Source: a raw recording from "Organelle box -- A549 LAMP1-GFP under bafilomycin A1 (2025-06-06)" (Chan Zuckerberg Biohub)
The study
Live A549 human lung adenocarcinoma cells, endogenously GFP-tagged at LAMP1 (a marker for lysosomes), were given bafilomycin A1 (5 or 50 nM), which blocks lysosomal acidification, or the vehicle DMSO, 3 h or 20 h before the first frame. Nine fields were filmed per condition, one well each; fields of a well may overlap and are not independent replicates.

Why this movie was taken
It is one field of the condition uninfected, 5 nM bafilomycin A1 given 3 h before filming (well 05), recorded as part of this dose and time collection and not chosen for what it shows. Top left: LAMP1-GFP. Top right: brightfield, one plane. Bottom left: nuclear stain. Bottom right: merge, GFP green and nuclear stain magenta. Spinning-disk confocal, 0.349 µm per pixel. Only 4 frames, at 3, 4.65, 5.65 and 6.65 h after treatment, so cells can move, divide or detach unseen between frames. GFP is a maximum projection that may not span the cells' whole depth. Fluorescence is reduced in size and shown at gamma 0.7 with fixed contrast; the brightest parts can saturate. Bleaching, drift and focus are uncorrected.

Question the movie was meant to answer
Do the amount, size, brightness or position of the LAMP1-GFP signal, or the cells and nuclei themselves, change between 3 and 6.65 h after 5 nM bafilomycin A1, and if so how?

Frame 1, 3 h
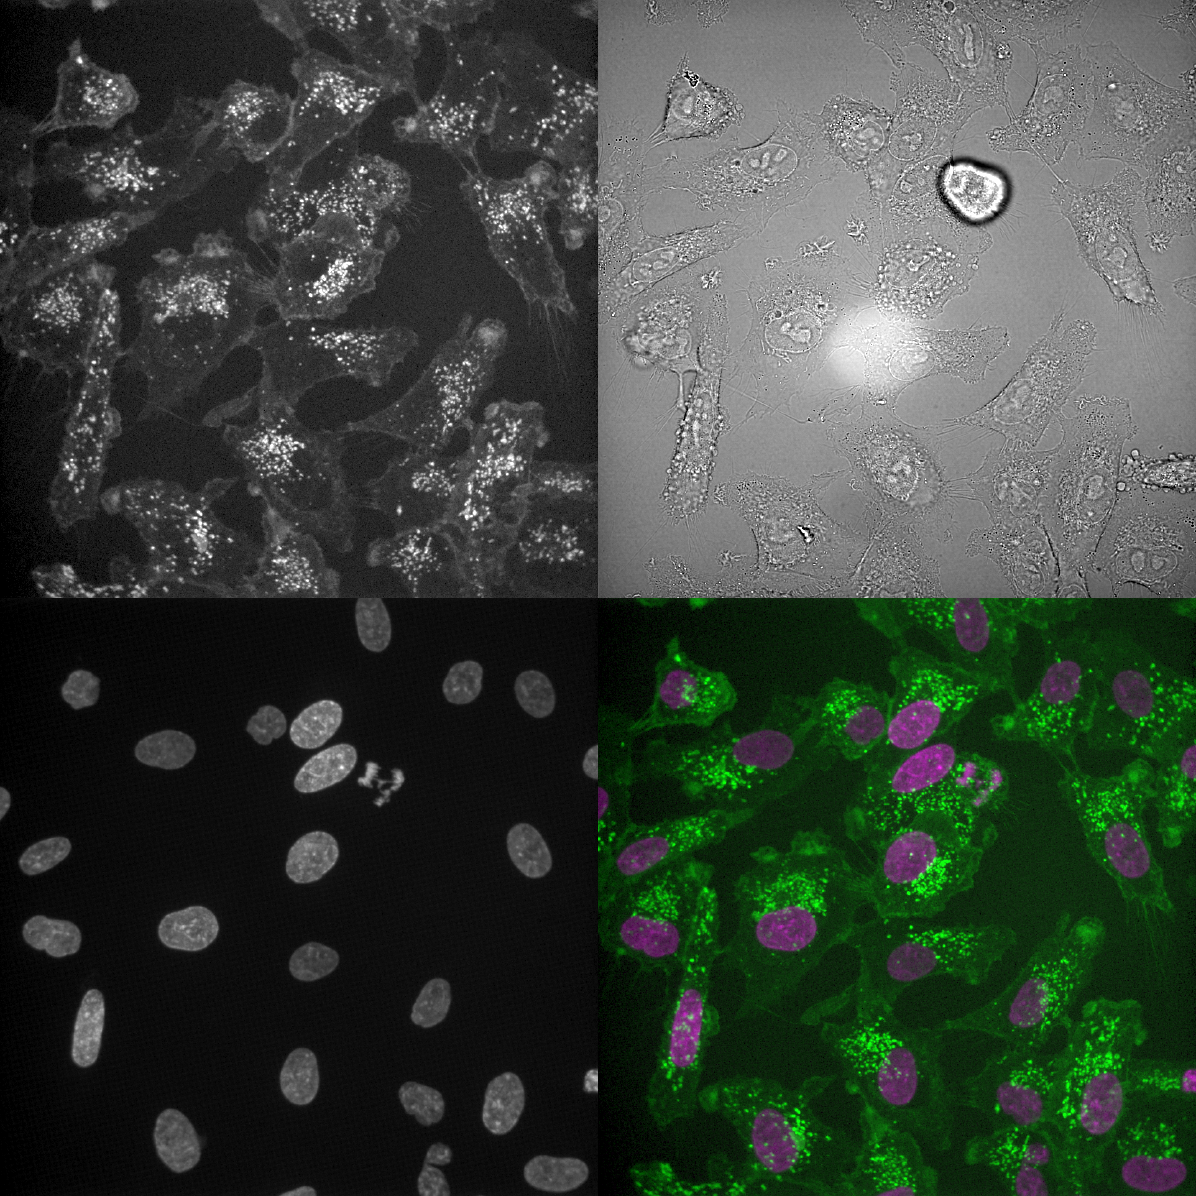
These A549 cells carry GFP on LAMP1, a heavily glycosylated protein of late endosome and lysosome membranes. Normally the V-ATPase pumps protons into these organelles so that their hydrolases can digest endocytosed and autophagic cargo, while motors carry them along microtubules between the cell centre and edge. Bafilomycin A1 blocks that pump; in HeLa and A549 cells this slows the passage of endocytosed EGF receptor toward lysosomes (PMC12563051), and in some other cells lysosomes become enlarged, more numerous or repositioned. LAMP1-GFP reports the membrane compartment but not its pH, so pump inhibition itself is invisible here.

Three hours into 5 nM drug, most cells are spread and attached, with ruffles and fine retraction fibres; several also carry small round blebs along their edges, as some vehicle-treated cells do at this time. Their lysosomes are mostly discrete puncta, concentrated beside the nucleus, probably around the microtubule-organising centre, with others scattered outward; in the narrow, elongated cell they line its length. Faint LAMP1 outlines the cell surface, consistent with a small plasma membrane pool. A vehicle field shows puncta of similar width (about 1.4 µm as imaged) and position, so no drug response can be read from this frame.

Most nuclei are smooth interphase ovals, though a few are lobed. One cell has rounded up, and its condensed chromatin lies in about three clumps joined by thin strands, without a nuclear outline. That suggests mitosis with chromosomes not yet aligned, or drawn toward more than two poles, although early death remains possible.

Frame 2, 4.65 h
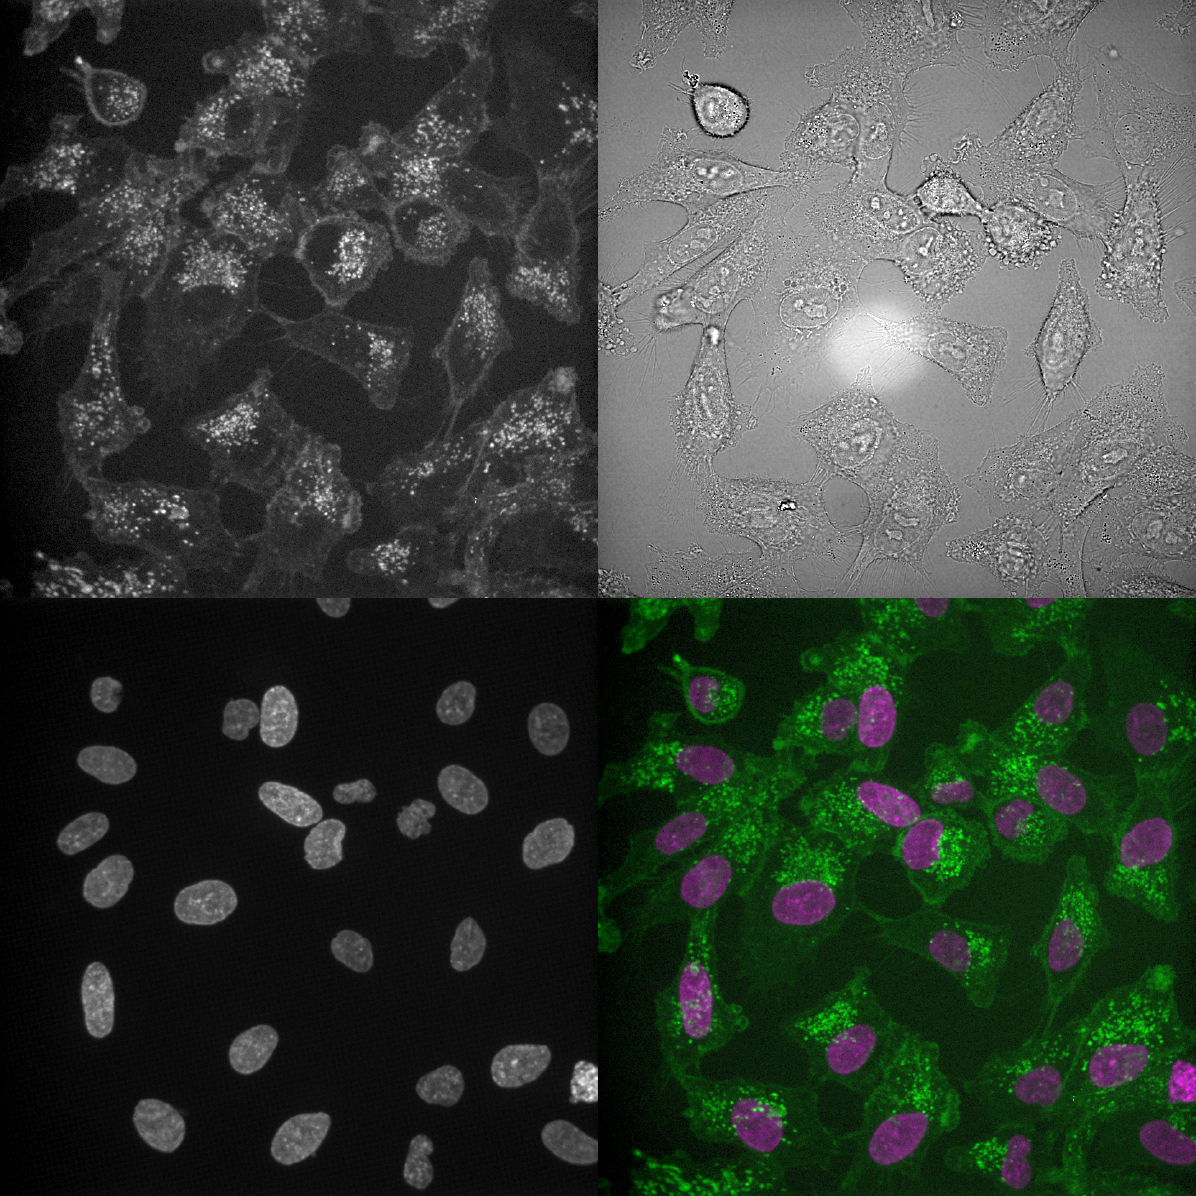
The rounded cell has very probably divided, so the irregular chromatin at 3 h belonged to a mitosis rather than early death. In its place lie two cells joined by a thin bridge, each with a small, lobed nucleus whose chromatin is looser than before. That fits daughters in early G1, rebuilding their nuclear envelopes before final abscission. Both contain LAMP1 puncta, so each inherited lysosomes. The lobing may be normal at this stage or reflect imperfect segregation.

The other cells keep migrating and changing shape. A previously spread cell has rounded while keeping an indented interphase-type nucleus; detachment or early rounding before mitosis are both possible. Another has contracted, with lysosomes packed against a notch in its nucleus, probably around the centrosome.

Elsewhere lysosomes remain discrete and mostly juxtanuclear, without obvious swelling. Many puncta look somewhat dimmer, but bleaching or focus could explain that, so a bafilomycin effect on LAMP1 is not established.

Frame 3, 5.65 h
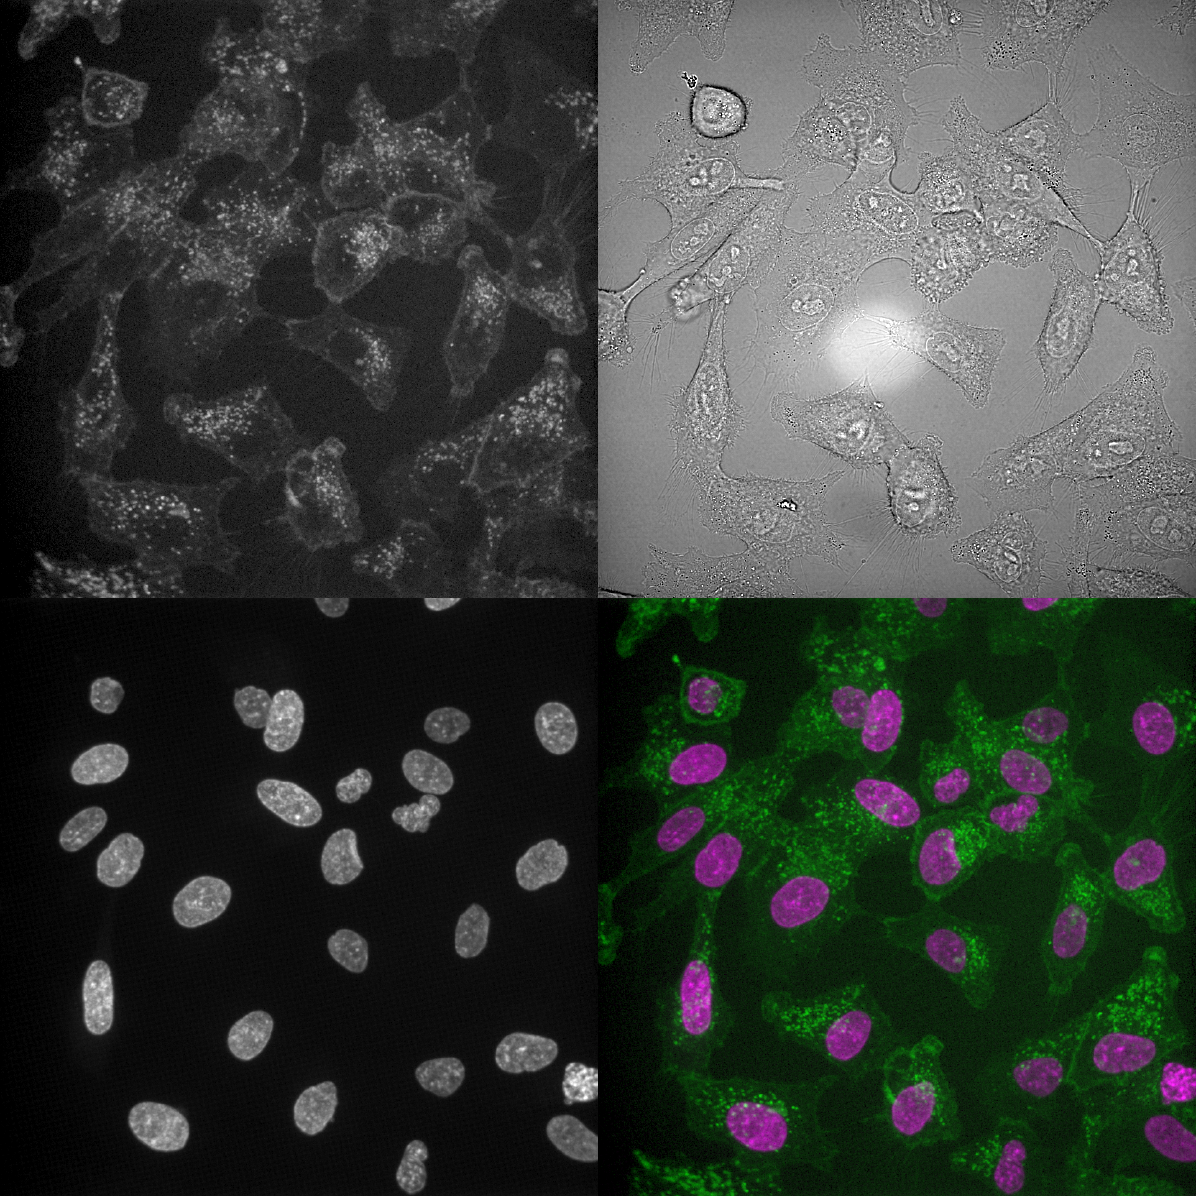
The two daughters are moving on from mitosis: both have flattened and re-spread among their neighbours. The thin bridge has shortened to a crease where the two cells still touch, so whether abscission has finished cannot be told. Their nuclei have filled out slightly, but one remains distinctly multilobed. The daughters hold similar amounts of nuclear stain (within about 25%), which argues against grossly unequal segregation; misplacing a few chromosomes or reassembling the envelope around scattered ones could still explain lobing that lasts an hour or more. Neither is tied to the drug.

The other rounded cell still has a small, uncondensed nucleus, which weakens the premitotic explanation and favours poor attachment or stress. Near the lower edge, a spread cell has pulled in, leaving retraction fibres and a curved LAMP1 band beside its nucleus, probably surface or folded membrane; its nucleus has shrunk in outline by about a fifth. In the notched cell, lysosomes remain packed in the nuclear indentation.

Across the field, LAMP1 puncta are down to a little under half their 3 h brightness but still discrete, juxtanuclear and no wider, so lost focus or swelling is unlikely to be the main reason. The nuclear stain has brightened by over half. Both changes also occur in vehicle-treated cells, so most of the GFP loss is probably bleaching, although some loss of LAMP1 from lysosomes cannot be excluded.

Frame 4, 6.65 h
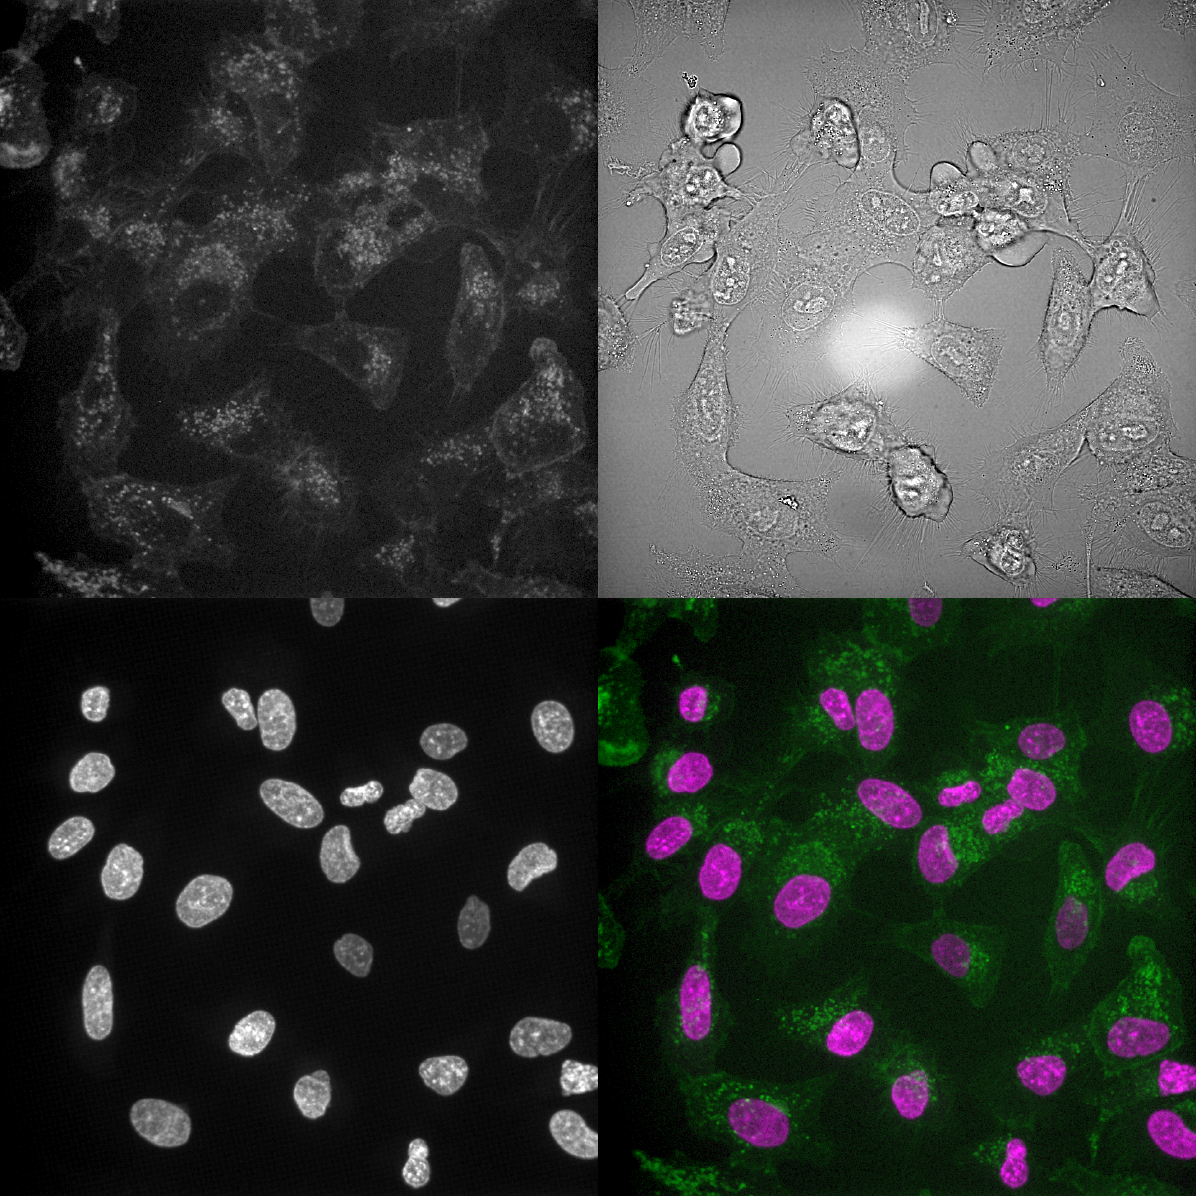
Several cells are now contracting and throwing out large smooth blebs, a shift toward acute stress, possibly early death, and unlike the fine blebs that dotted some cell edges at 3 h. The two daughters have pulled in and bear such blebs, still meeting at a dense point where their bridge had been, and their lobed nuclei have shrunk and brightened. The long-rounded cell and the neighbour just below it have blebbed too. These blebs appear largely free of LAMP1 puncta, as expected where membrane lifts off the actin cortex and fills with cytosol. Nuclei in several other retracting cells lose about a fifth of their area while those in well-spread cells hardly change, but none clearly fragments, so apoptosis is not established.

The response is uneven, and it is not unique to the drug: vehicle fields also contain contracting cells with large blebs by this time. In a 50 nM field, by contrast, nearly all cells have rounded, so drug toxicity may add to a stress shared by all wells, such as light damage, perhaps aided by the DNA dye.

In one cell near the right edge, the nucleus has become clearly notched, with lysosomes packed in the hollow; they had already lain on that side of the nucleus before the notch deepened. Elsewhere puncta remain mostly juxtanuclear and no wider at their typical size, but at about a third of their 3 h brightness. Contraction bunches some together, so any tighter clustering need not reflect blocked acidification.

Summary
A549 lysosomes digest cargo in a lumen acidified by the V-ATPase, while motors and the cytoskeleton set their position. Bafilomycin A1 blocks the pump, but LAMP1-GFP reports the membrane, not pH. At 3 h the cells were mostly spread, some with fine edge blebs, with discrete, mainly juxtanuclear lysosomes; one rounded cell held condensed, irregular chromatin. By 4.65 h that cell had very probably divided: two daughters with small, lobed nuclei were joined by a thin bridge, each with LAMP1 puncta. Another cell had rounded without condensing its chromatin. By 5.65 h the daughters had re-spread but still touched where the bridge had been, and a cell near the lower edge had retracted. By 6.65 h both daughters, the long-rounded cell and a neighbour bore large blebs, and several other cells had contracted with smaller, brighter nuclei. Many neighbours stayed spread. LAMP1 puncta dimmed throughout but stayed discrete and mostly juxtanuclear.

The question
Brightness and cell shape change; lysosome size and position do not measurably. Punctum brightness falls to about a third of its 3 h value, losing roughly 30% at each imaging round although the first gap was longer, which fits bleaching by exposure. Two vehicle fields also fade, to about 40 to 45%. The fade is slightly steeper in two 5 nM fields and much steeper in one 50 nM field, so some drug-linked loss is possible but rests on one well per condition. Typical punctum width (1.3 to 1.4 µm, near the resolution of the data) and distance from the nucleus (weighted mean about 8 µm) hold steady; small changes in size, or in number as they dim, cannot be judged. The cells do change: one division (3 to 4.65 h), then contraction, large blebs and nuclear compaction, mainly at 6.65 h. Vehicle fields show some of this too, and a 50 nM field far more. Nothing here can be assigned to 5 nM bafilomycin.

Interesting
1. Both daughters began with lobed nuclei after a disordered-looking mitosis, and both blebbed by 6.65 h. They shared the nuclear stain almost equally, so any missegregation was small; faulty envelope reassembly is the alternative. A vehicle cell also carries a lobed nucleus with a micronucleus, and in another field of this well a metaphase cell re-spread without visibly dividing. Mitotic error may thus be a background or imaging effect; links to drug or blebbing are guesses. Frequent imaging with histone and lamin markers, with and without drug, would test this.

2. Lysosomes sit in nuclear hollows, in one cell from 4.65 h and another clearly at 6.65 h. In both, the cluster already lay beside a smoother nucleus before the hollow formed, so it did not simply fill an existing one. A centrosome-centred organelle cluster may indent the nucleus, perhaps as the cell contracts; the cause is unproven. Labelling centrosomes and microtubules, then dispersing lysosomes toward the periphery, would test it.

3. The nuclear stain brightens a little over twofold between 3 and 6.65 h, mostly after 4.65 h and even in some spread cells, as GFP fades. Vehicle cells brighten as much, so the drug is not needed; continued dye uptake is likely. DNA dyes such as Hoechst can damage cells by binding or when excited (PMC5962532), so dye-sensitised light damage could underlie the stress shared with vehicle wells. Confidence is low, and the dye here is not named. Varying dye and light dose in DMSO and bafilomycin wells, with a caspase reporter, would test it.

